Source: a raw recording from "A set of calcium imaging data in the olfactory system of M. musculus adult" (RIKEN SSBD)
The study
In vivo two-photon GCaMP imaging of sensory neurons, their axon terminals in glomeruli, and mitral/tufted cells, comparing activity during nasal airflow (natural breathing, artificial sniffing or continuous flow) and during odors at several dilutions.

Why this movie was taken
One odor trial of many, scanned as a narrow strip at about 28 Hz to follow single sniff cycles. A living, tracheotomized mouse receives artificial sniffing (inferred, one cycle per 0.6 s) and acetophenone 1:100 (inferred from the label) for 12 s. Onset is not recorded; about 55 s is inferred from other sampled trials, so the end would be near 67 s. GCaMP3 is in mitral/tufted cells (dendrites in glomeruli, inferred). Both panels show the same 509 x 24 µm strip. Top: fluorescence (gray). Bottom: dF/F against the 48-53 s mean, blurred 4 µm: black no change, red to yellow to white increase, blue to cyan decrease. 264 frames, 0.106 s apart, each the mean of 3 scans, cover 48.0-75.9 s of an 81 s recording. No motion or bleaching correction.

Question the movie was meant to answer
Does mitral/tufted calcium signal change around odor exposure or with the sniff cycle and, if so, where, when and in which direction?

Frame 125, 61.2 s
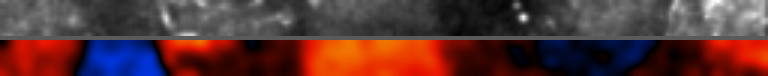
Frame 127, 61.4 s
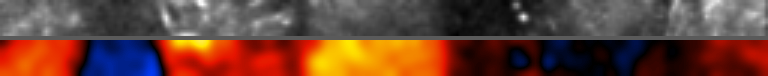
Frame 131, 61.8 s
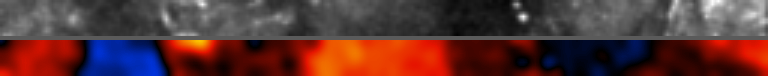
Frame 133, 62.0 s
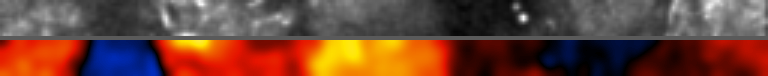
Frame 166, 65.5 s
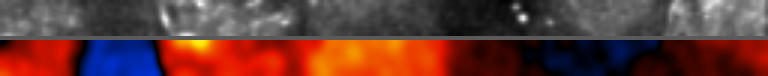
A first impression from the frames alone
A strongly excited glomerular territory switches to suppression that far outlasts the odor. Seen: signal peaks near 93% at 55.9 s, crosses its mean near 58.7 s, and is still about 21% low at 75.9 s, within the borders of the first rise. Raw fluorescence dims as well. The territory has almost no sniff ripple while both neighbours ripple strongly, so it is not simply sharing their light. The notes report the same switch in three other trials. Inference: the steadiness of the low favours a withdrawn tonic drive or a slow intrinsic or inhibitory state over inhibition renewed at each sniff. Because recovery is never seen, its duration is unknown.

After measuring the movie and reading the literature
Strong odor darkens one glomerulus beyond odor end
In four of four trials on one mouse, one of the first odor-map units to respond to a strong odor flared for about two seconds, then fell below its resting level while the odor was still on and stayed there, with no detectable rhythm from the nasal air puffs, until the recording excerpt ended about nine seconds after the odor.

What could not be tested comes first: these files hold no axon, glutamate, pharmacology, blank, low-dose or reference-dye recording. The cause is therefore inferred, and the claim covers one glomerulus-like territory in one animal.

Within that limit the switch is real. In 4 of 4 trials the territory is among the first to brighten, peaks near 55.7 s, crosses its baseline at 58.4-59.1 s while odor is still on, and ends 31-41% low on my gray scale; the color panel gives about 28% in the main trial. Neighboring territories move the other way during odor. Texture and borders persist, and the level relative to a right-hand reference region is largely back at the start of each later trial. Bleaching, gross focus change, and the averaging or excerpting of the data do not explain it. The excerpt does hide any recovery after 75.9 s; a faint upward slope in 4 of 4 trials means that the low is not perfectly flat.

The sniff rhythm adds information. The territory shows a modest sniff ripple before odor and none above noise afterwards, 4 of 4 trials, at 4-12% of its earlier size. A dimmer strip still shows ripple in 4 of 4, so the measurement could have seen it. But ripple also falls elsewhere: to about half to three quarters in both neighbors, and more in two other regions, one of which has little or no low. Ripple loss is thus extreme here rather than unique, and does not alone prove silencing.

During odor a small ripple remains. It is mostly compatible with light from neighbors: 8-13% scatter predicts the drop at 67 s within about 15% in 3 of 4 trials and poorly (61%) in trial 11. The corrected result shifts with the assumed fraction, and residual ripple exceeds noise in 2 of 4 trials, so weak surviving odor drive is possible.

The first reader's inference, withdrawn drive or a slow state rather than inhibition renewed at each sniff, is partly supported. I favor lost excitatory drive, perhaps through sensory-neuron adaptation or depolarization. The nearest opened paper pairs M/T suppression with reduced glutamate and shows stronger adaptation at high concentration (PMC8059884). Sensory neurons can be silenced by depolarization, though chiefly without OMP (PMC7198493). Evidence that the bulb itself adapts (PMC8474650) keeps inhibition a serious rival. What remains new is the combination, in one glomerulus, of excitation-to-low switching with loss of the airflow rhythm beyond odor. The probable source and Lecoq 2009 were not readable, so originality is unproved.

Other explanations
1. Inhibition within the bulb (intraglomerular, presynaptic GABA-B, lateral), about 30%. For: the right neighbor ramps up as this territory falls; bulb-level adaptation is documented. Against: no sniff modulation after odor, and no clear release when neighbors switch off at 67 s. Slow or saturated inhibition, including presynaptic inhibition that would itself reduce drive, is not excluded.
2. M/T afterhyperpolarization or transmitter depletion, about 11%. For: smooth, follows a strong transient, slight recovery slope. Against: the patch at x 315-430, with larger sustained dF/F, returns near baseline.
3. Focus, drift, bleaching or hemodynamic absorption, about 4%. Against: sharp borders, kept texture, baseline back in later trials, opposite sign in neighbors during odor. No reference channel.
4. Neighbor light: cannot make the low, but explains much of the residual ripple and offset step.

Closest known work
NEAREST OPENED: PMC8059884, glutamate and calcium imaging of M/T glomeruli: concentration-dependent adaptation, suppression paired with reduced glutamate, sensory adaptation offered as one cause. Left as new, in the passages read: a single glomerulus going from strong excitation to a low outlasting a 12 s odor by about 9 s, with its sniff ripple lost.
PMC4585128 (opened): 30 s odor reduces later odor responses for minutes, attributed to the periphery; tests later pulses, not baseline calcium or ripple.
PMC7198493 (opened): silencing of sensory neurons, mainly in OMP knockouts; not bulb output.
PMC8474650 (opened): output adapts more than input, some glomeruli change polarity across pulses; supports a rival.
PMC11908152 (opened): sensitive glomeruli non-monotonic with concentration, attributed to inhibition.
PMC13116878 (opened): basal glomerular calcium depends partly on airflow-driven sensory spiking.
PMC6666444, Lecoq 2009 (not opened; not in the open collection): probably closest by title.

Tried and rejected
Bleaching, gross focus change, drift and clipping (see details). Fixed ROI for trial 11 (misaligned; those values in a check discarded). Raw-data handling: averaging 3 scans leaves 5.7 frames per sniff and the dim strip shows ripple survives the averaging, smoothing, 8-bit gray and video compression; spatial averaging cannot make a low opposite to both neighbors; baseline choice (48-53 s) cannot, because raw gray dims too. The excerpt stops at 75.9 s, so recovery within a trial is unseen. Earlier overstatements dropped: 'flat floor', 'blind to odor offset', ripple loss unique to this territory, 7-13 SD.

